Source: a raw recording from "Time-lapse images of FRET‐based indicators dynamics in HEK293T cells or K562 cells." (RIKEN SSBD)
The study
Clustered protocadherins are adhesion proteins involved in neuronal self-recognition. Two HEK293T populations, one carrying a FRET donor and one an acceptor on the protocadherin ectodomain, were mixed and imaged live 24 h later. The collection compares original with optimized linkers and matched with mismatched protocadherin pairs.

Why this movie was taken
It is one of several recordings of a mismatched pair with optimized linkers. Donor cells express mouse γB2γA3 chimera (γB2 with EC2-EC3 from γA3) with mTurquoise2 in EC1; acceptor cells express γB2 with Venus in EC5. Both lack the intracellular domain. Top panel, cyan: donor, 405 nm excitation. Bottom, yellow: acceptor, excited directly at 515 nm, so not a FRET channel. Both show the same 27.6 x 7.2 µm field, one confocal plane, 60 frames about 1.04 s apart (0 to 61.4 s). Between frames 10 (9.3 s) and 11 (10.4 s), a 515 nm pulse was aimed at an undrawn 2.8 µm circle, about 32% from the left and 40% from the top of each panel, to bleach Venus. In this assay, donor brightening there would indicate FRET. Images are lightly smoothed, enlarged 3x, with fixed contrast per channel and no drift or fading correction; the brightest acceptor pixels saturate.

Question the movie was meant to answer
Does donor signal in the targeted spot change after the pulse, or not, for this pair?

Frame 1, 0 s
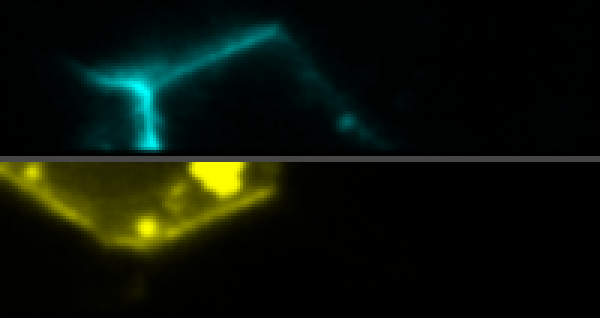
HEK293T cells from two populations meet here: an acceptor cell carries Venus-tagged γB2, and at least two donor cells beneath it carry the mTurquoise2-tagged chimera. Clustered protocadherins normally recognise partners on a neighbouring cell by pairing EC1-EC4 head to tail, so EC1 of one molecule lies near EC4 of the other. That should bring mTurquoise2 in EC1 close enough to Venus in EC5 for FRET. Because EC2-EC3 carry much of the specificity, the γA3 domains in the donor should disfavour this pairing. The pulse will destroy Venus at one spot; if Venus is quenching mTurquoise2 there, the donor should brighten.

Before the pulse, both proteins have reached the plasma membrane. The acceptor cell's lower edge coincides with the sloping donor border, and the target lies on that shared contact. Overlap shows only that the membranes are apposed, not that the protocadherins bind. Donor signal is strongest where two donor cells appear to meet, which fits two labelled membranes together, perhaps with matched chimeras accumulating. It is weaker at the target and fainter still along the border lacking acceptor. Venus also fills bright internal bodies, probably secretory or endosomal compartments; one lies beside the contact, slightly left of the target.

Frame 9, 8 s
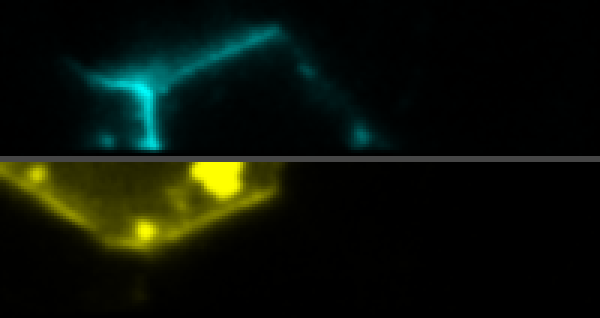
Both cells hold the shared contact steady, giving a baseline of about 8 s before the pulse. Venus-γB2 persists along the acceptor edge, and the donor chimera keeps its pattern, strongest at the donor-donor contact, with no clear rise at the target. A stable border still does not tell us whether the mismatched proteins bind.

The donor cells, meanwhile, are moving chimera in small puncta, probably endocytic or secretory carriers, although mobile membrane folds are possible. One shifts roughly 1 µm along the acceptor-free border, mostly after 5 s. Another is seen from about 4 s just inside the sloping contact, within the target area, and moves toward the donor-donor junction, leaving the target by 8 s. This traffic matters to the assay: a punctum entering or leaving the spot could change donor signal without FRET. In the acceptor cell, the large Venus-filled bodies barely move, while a fainter compartment beside them changes shape.

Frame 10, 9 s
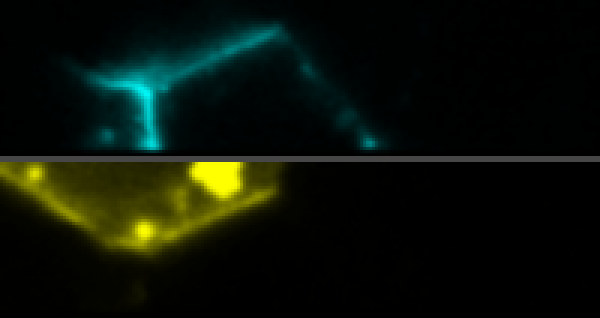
This is the last baseline state before the pulse, and the targeted contact enters it unchanged. The Venus-γB2 edge and the facing chimera-bearing donor membrane hold their position and approximate brightness, and no distinct donor punctum now lies in the target. Later donor brightening can therefore be judged against a fairly flat starting level, although whether any Venus is quenching mTurquoise2 here remains unknown.

Chimera traffic continues well outside the target, along the acceptor-free donor border. The bright punctum farthest from the acceptor cell moves about half a micrometre farther away in roughly a second, and a dimmer one appears behind it. That speed would suit motor-driven carriers, but a shifting membrane fold is also possible; the dimmer punctum may have split off or entered the focal plane.

In the acceptor cell, the faint Venus compartment becomes more strand-like. It reaches the target's inner edge, so the pulse may bleach some internal Venus that cannot contact the donor's ectodomains.

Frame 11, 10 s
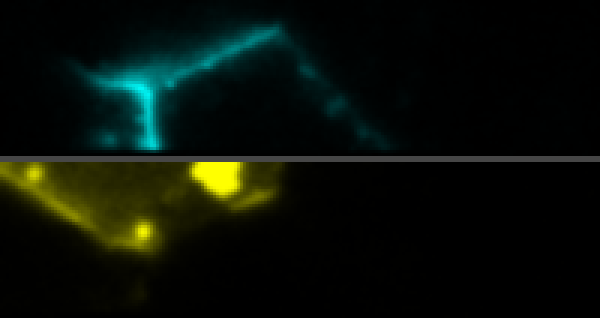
The pulse has destroyed the Venus fluorescence on the acceptor cell's membrane at the target. Venus-γB2 there drops to about a sixth of its earlier level, leaving a gap about 3.5 µm long between the small bright body and a surviving stretch near the corner of the contact. The cell has not retracted: the facing donor membrane is still in place, so the fluorophore is lost, not the contact. The internal Venus strand has also nearly vanished and the nearby interior has dimmed, so some intracellular Venus was probably bleached too.

The donor chimera along the bleached contact averages about 12% brighter than before, but the rise is patchy. Most of it sits in two puncta: one at the end next to the donor-donor junction, probably the punctum that had left the target shifting back in, and a brighter one about 0.6 µm from the target's centre toward the corner, where a spot also flickered at 1-2 s. Between them the rise is about 4%, within the earlier fluctuation. Loss of quenching should appear at once, along the whole bleached stretch, and last while Venus stays dark; matched γB2 pairs recorded the same way jump by about 20% and 57%. This frame alone cannot separate a small FRET loss from traffic.

On the acceptor-free border, the bright punctum farthest from the acceptor cell is gone, having left the plane or the field, while a dimmer one lies closer to the corner.

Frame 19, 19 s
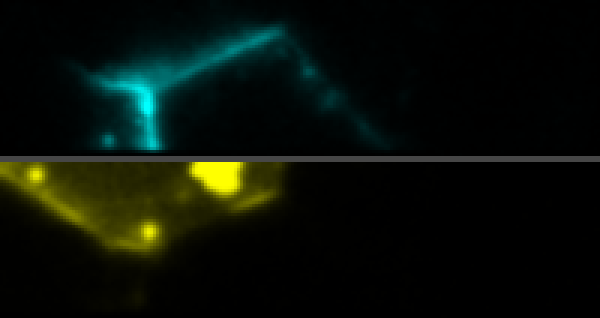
The bleached contact stays in place, and about 9 s after the pulse the donor chimera along it still shows no sustained brightening. The two puncta seen in the target at 10 s are gone or reduced to a trace by 11 s, and from 11 to 19 s the donor there averages within 1% of its baseline. That supports brief traffic or folding rather than lasting loss of quenching, and argues against strong FRET for the mismatched pair. Since other donor membrane faded by about 3% in the same interval, a true rise of a few percent could still be hidden.

Venus-γB2 in the gap climbs only from about 17% to 24% of its starting level within 5 s and then levels off, without restoring a membrane line. Replacement by lateral diffusion or delivery is therefore slow here, perhaps because molecules are held in assemblies, or because nearby Venus was also depleted. A faint internal compartment reappears beside the large body, probably moving in with unbleached Venus.

The clearest donor change lies outside the target. A faint spot beside the donor-donor junction at 16 s becomes a bright punctum touching it at 18 s, and by 19 s the upper junction is brighter. A chimera-filled carrier probably docked there, but fusion is not shown, and a membrane fold remains possible. This local rise is not evidence of FRET.

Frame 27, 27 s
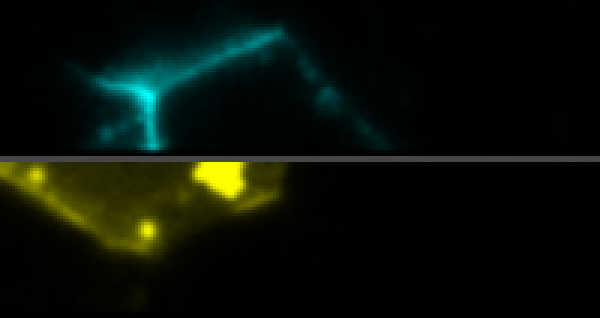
The targeted contact still gives no FRET-like response: 17 s after the pulse, the donor chimera facing the bleached membrane stays near its earlier level, with only slight flicker. The Venus-γB2 gap also remains, so little unbleached protein has diffused or been delivered into it. Some donor fading could hide a small rise, but strong loss of quenching looks increasingly unlikely.

The extra chimera at the donor-donor junction does not last. Its bright patch shifts toward the corner shared with the acceptor cell by about 21-22 s, lingers there until about 26 s, and weakens at 27 s. Membrane fusion followed by lateral spreading could do this, but so could a carrier or fold moving along the junction and out of focus.

In the neighbouring donor cell, a faint strand at 27 s links a persistent punctum to the junction, possibly a membrane tubule or fold. Puncta along the acceptor-free border also keep rearranging, so donor membrane traffic continues independently of the bleached spot.

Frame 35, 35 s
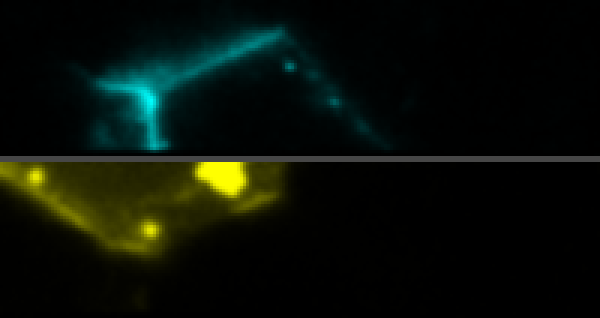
About 25 s after the pulse, the donor chimera along the bleached contact still has not brightened, and the Venus-γB2 membrane gap remains open. This continues to argue against strong FRET in the mismatched pair, while the slow refilling means bleached acceptors have not simply been replaced. Just beyond the gap toward the corner, where most Venus survives, the same contact brightens by 10-17% between 29 and 33 s, with a distinct spot at 32-33 s that is gone at 34 s. Donor signal here can therefore rise and fall without bleaching, probably through carriers or small folds. The upper donor-donor junction also brightens at 34-35 s.

Inside the acceptor cell, the faint Venus compartment stretches by 34-35 s into a strand reaching the large bright body, at the target's inner edge. Unbleached Venus is probably moving through a tubular secretory or endosomal compartment, but none is visibly delivered to the gap.

In the donor cell, a compact punctum appears at 33 s just inside the acceptor-free border near the corner, and it barely moves by 35 s. Another on that border shifts about 0.9 µm toward the corner between 31 and 34 s, then slips back slightly, as a motor-driven carrier might, though a fold remains possible. The neighbouring donor cell's punctum fades by 35 s.

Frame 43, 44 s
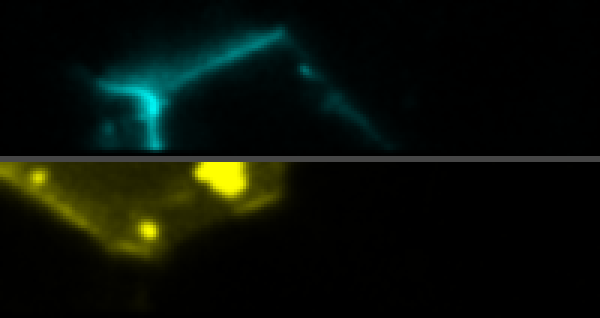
The mismatched contact still shows no FRET-like response 34 s after the pulse: the donor chimera facing the bleached membrane has not brightened, and the Venus-γB2 gap has not visibly refilled. The internal Venus compartment rounds up by 36 s, then changes shape repeatedly without reaching the gap.

Donor membrane traffic remains the main activity. A small chimera punctum beside the lower donor-donor junction climbs slowly at 41-43 s, and a spot lies roughly 1 µm higher by 44 s, near the corner shared with the acceptor cell. If this is one carrier, that burst suits motor transport, though a travelling fold is possible. In the neighbouring donor cell, a strand reaches toward the junction at 39 s and becomes a compact punctum by 40 s, so the brief link seen at 27 s recurs.

On the acceptor-free border, the punctum inside the corner dims and approaches the membrane at 39-40 s, then joins it by about 42 s as it slides away from the corner. A bright one farther along becomes diffuse between 41 and 43 s, through fusion and spreading or loss of focus.

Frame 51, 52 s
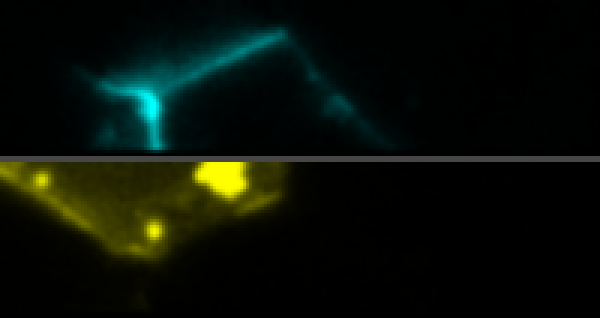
The mismatched contact still shows no FRET-like response 42 s after the pulse. The donor chimera facing the bleached membrane keeps its level, apart from slow fading, and the Venus-γB2 gap remains largely unfilled, so slow acceptor replacement still preserves the test. The small Venus-filled body drifts about a quarter of a micrometre toward the target without visibly supplying the gap, while the faint internal compartment thins and dims.

The chimera spot climbing the donor-donor junction merges with its upper end by 45-46 s, and is no longer distinct at 47 s. The upper junction then returns to its starting brightness at 48-50 s and brightens again by about 20% at 51-52 s. The first carrier or fold thus leaves no lasting extra signal, and a second arrival or refolding probably causes the new rise; fusion is not resolved.

On the acceptor-free border, the punctum near the corner dims at 49 s, is compact and bright again at 50 s, then slips about half a micrometre farther away at 51 s and fades. That flicker fits an object bobbing through the focal plane. The patch that had become diffuse by 43 s condenses into a spot at 47-49 s, then broadens again. This weakens the earlier suggestion of fusion and spreading, favouring a shifting fold or a carrier moving through focus.

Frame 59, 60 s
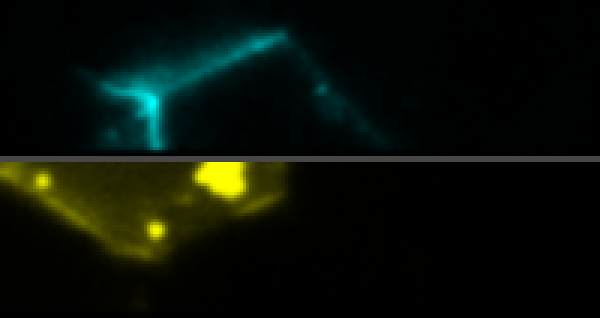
The mismatched contact gives no FRET-like response 50 s after the pulse: the donor chimera facing the bleached stretch stays close to its earlier level, about 6% lower from fading, and the Venus-γB2 gap remains open. A bright donor spot does appear by 59 s near the contact's corner, but it lies nearly 3 µm from the target's centre, where most Venus survives and where similar spots came and went at 32-33 s and around 40 s, so local traffic or a fold is likelier than lost quenching. Little FRET fits weak mismatched pairing, but does not prove the proteins never bind; a small donor rise could be masked by fading.

On the acceptor-free border, the patch condenses into a punctum by 53 s, which stays nearly still until 57 s, then moves about 0.7 µm toward the corner by 59 s. Dim signal remains behind, as if a carrier left a broader membrane patch. At the donor-donor junction, spurs flank the membrane at 55 s; one disappears by 56 s while the other persists, probably a small fold or a docked carrier. The upper junction dims as that spur is lost.

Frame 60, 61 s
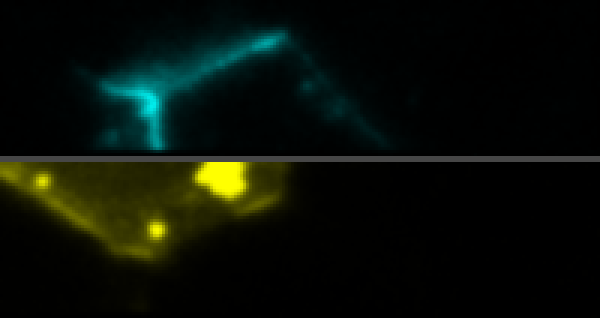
The mismatched contact ends the recording without a FRET-like response. About 51 s after the pulse, the donor chimera facing the bleached stretch shows no sustained rise, and the Venus-γB2 gap is still largely open, so lost acceptors were not simply replaced. Little FRET fits the γA3 EC2-EC3 domains disfavouring pairing with γB2, but this movie alone cannot exclude weak binding, a small rise masked by fading, or binding in a geometry that gives little FRET. The donor spot near the corner lengthens toward it and is now about 25% above the contact's early level, yet it lies outside the target where Venus survives, so membrane traffic or folding can raise donor signal as much as a modest FRET response would.

In the last second, the donor cell's punctum on the acceptor-free border leaves the membrane, appearing dimmer about 0.6 µm inside the cell while the border and broader patch remain. If it is the same object, this favours an internal carrier over a fold, perhaps moving inward after endocytosis, although no scission is resolved. In the acceptor cell, the faint Venus compartment becomes more diffuse without refilling the gap.

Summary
Clustered protocadherins pair EC1-EC4 head to tail across cell contacts (PMC5106212), which should bring mTurquoise2 in EC1 near Venus in EC5. In this donor chimera, EC2-EC3 come from γA3, which should disfavour pairing with γB2. From 0 to 9 s, an acceptor cell and at least two donor cells held a steady contact, with donor signal strongest at the apparent donor-donor junction. By 10 s the pulse had bleached Venus-γB2 along the targeted membrane to about a sixth of its level. The donor membrane stayed in place, so the fluorophore was lost rather than the contact. The donor there rose about 12% for one frame, mostly in two puncta, then showed no sustained brightening through 61 s, and the Venus gap stayed largely open.

Chimera traffic continued meanwhile. The upper donor-donor junction brightened at about 19 s, faded after 26 s, and brightened again at 34-36, 44-46 and 51-55 s. The contact just outside the target, toward the corner, brightened at 29-33 s, around 40 s and at 59-61 s. On the acceptor-free border, puncta shifted throughout, and one apparently moved inside the cell at 61 s. Venus-filled internal bodies persisted in the acceptor cell, and a fainter compartment repeatedly changed shape.

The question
No: I see no sustained FRET-like rise in donor signal at the targeted spot. At 10 s the donor is about 12% above baseline, but the excess is concentrated in two puncta that are gone or reduced to a trace by 11 s, while Venus stays bleached. From 11 to 19 s the donor averages within 1% of baseline, while unbleached donor membrane fades about 3%; by 52-60 s it is about 6% lower. Measured the same way, two other mismatched recordings change by about -2% and +6%, whereas three matched ones jump by about 20%, 21% and 57% and stay raised.

The movie excludes a matched-pair-sized response, but a rise of up to about 5% could hide under fading, focus changes or traffic. Absence of FRET does not prove absence of binding, although in surface-binding assays isoforms of this family showed no heterophilic trans binding (PMC8901172).

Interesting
1. Venus-γB2 barely refilled its gap in 51 s, although it lacks the intracellular domain. Signal rose from about 17% to 24% within 5 s, then stopped, and the gap stayed about 3.5 µm long. Contacts in three matched-pair recordings refill just as poorly, so immobility does not track pairing; cis assemblies, or depletion of the nearby mobile pool, are possible. Slow refilling: confident; cause: unsure. Test by comparing recovery at free edges and contacts, and with cis-interface mutants.

2. The donor chimera is about three times brighter along the acceptor contact than along the acceptor-free border. Weak trans binding could concentrate it without efficient FRET, but haze on the acceptor side suggests a tilted membrane could do the same. Difference: confident; enrichment: low confidence. Test with z-stacks, a neutral membrane marker and acceptor-negative neighbours.

3. Chimera puncta move in bursts and then stall, and one apparently entered the cell at 61 s. They may be endocytic or secretory carriers recycling adhesion protein. They also make single frames unreliable: local donor signal rose 10-25% with no bleaching. Movement: confident; carrier identity: moderate to low. Test with Rab5 and Rab11 markers, surface-labelled chimera, and dynamin or microtubule inhibition.

